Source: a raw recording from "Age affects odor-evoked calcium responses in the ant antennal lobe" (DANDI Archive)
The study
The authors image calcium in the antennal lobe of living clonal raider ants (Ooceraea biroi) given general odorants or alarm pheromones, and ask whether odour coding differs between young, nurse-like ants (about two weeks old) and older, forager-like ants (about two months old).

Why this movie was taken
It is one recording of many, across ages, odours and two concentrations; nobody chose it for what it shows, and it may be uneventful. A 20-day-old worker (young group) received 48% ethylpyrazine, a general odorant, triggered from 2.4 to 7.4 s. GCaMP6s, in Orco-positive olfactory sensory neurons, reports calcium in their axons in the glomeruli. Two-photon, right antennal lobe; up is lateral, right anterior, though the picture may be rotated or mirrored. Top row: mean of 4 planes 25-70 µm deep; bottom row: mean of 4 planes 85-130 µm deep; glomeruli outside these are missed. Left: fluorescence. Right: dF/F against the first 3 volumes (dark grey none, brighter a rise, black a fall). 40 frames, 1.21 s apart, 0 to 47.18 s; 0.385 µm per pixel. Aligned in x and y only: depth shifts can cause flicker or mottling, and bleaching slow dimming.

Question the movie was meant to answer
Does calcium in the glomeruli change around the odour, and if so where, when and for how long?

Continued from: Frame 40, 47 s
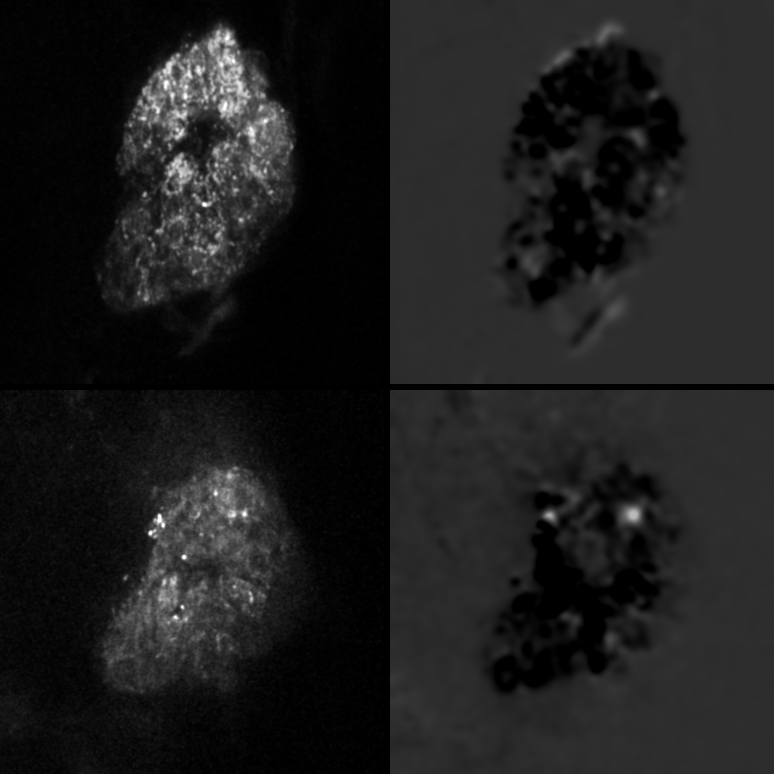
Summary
In this young worker, GCaMP6s reports calcium in the antennal-lobe terminals of Orco-positive sensory neurons. Odorants open receptor-Orco channels in the antenna, and the resulting spikes load these terminals with calcium and drive transmitter release. In insects, axons sharing a receptor generally converge on one glomerulus, so an odour should brighten particular glomeruli.

No glomerulus had clearly responded by 6 s, with the valve open. One small deep glomerulus then rose from 7-8 s to about 150% above its start at 15 s, held 115-155% to 30 s, and sank to about 75% by 47 s; dips at 34 and 45 s came with whole-lobe shifts. A neighbouring deep glomerulus rose more than 40% by 12 s and a shallow lobe-edge patch about 30% by 15 s; both were back near or below their start by 33 s.

Another small shallow glomerulus, at the lobe edge near the strand, swung down at 1 s and up at 2 s, before any odour response, then fell at 8 s and stayed about 25-60% below its start. Broad darkening of about 20% grew but partly reversed, as at 27 and 36 s, so it is tissue movement plus bleaching, not evidence of lobe-wide inhibition.

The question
Yes, probably. Calcium rises in a sparse set of terminals: one deep glomerulus strongly, and a neighbouring deep glomerulus and a shallow lobe-edge patch weakly. Onset is about 5-6 s after the valve trigger, and the rises last about 20 s for the weak responders and more than 40 s for the strong one. Two things argue that this is odour-driven rather than depth drift. In a second ethylpyrazine recording from this ant, the same three places rise at about 5-9 s and stay raised for tens of seconds, within a much broader deep response; with alarm pheromone none of them rises. And the rises grow smoothly over several volumes, unlike structures flickering with tissue shifts. One recording without a blank-air trial cannot prove it, and depth movement blurs exact sizes.

The lobe-edge fall is not established as odour-driven suppression. The glomerulus swung before the odour, dropped similarly with alarm pheromone, and did not clearly drop in the second ethylpyrazine recording. Weak responses, or responses outside these planes, could be missed.

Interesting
1. The deep glomerulus stays loaded for tens of seconds after a 5 s pulse while its neighbour recovers. Lingering odour should prolong both, so one receptor type may be more sensitive or release ethylpyrazine slowly; in flies some ligands, reportedly including certain pyrazines, keep a receptor firing for minutes (PMC4735300), and sensory axons can hold calcium after odour offset (PMC5960692). Confidence is moderate for a real prolonged response, and low for the mechanism. Dilution series, pulses of different length, an odour sensor at the antenna and recordings from single sensilla would test it.

2. The lobe-edge glomerulus fluctuates alone, then stays low. One receptor type may fire in spontaneous bursts and later fall silent; in flies some odorants silence such basal firing (PMC5676773). Confidence is low, because drift contributes. Long odour-free recordings, blank-air trials and a calcium-insensitive reference fluorophore would test this.

3. Shallow terminals outline several glomeruli as rings at 34-35 s, then look filled again by 36 s. Sensory axons may be concentrated at glomerular rims, as in honeybees, where their branches stay mainly in the outer zone while projection-neuron dendrites span the whole glomerulus (PMC4148592). Confidence is moderate for the rim arrangement here, and low for what fills the cores. High-resolution stacks of fixed lobes, with sensory axons, synapses and projection neurons labelled, would test it.

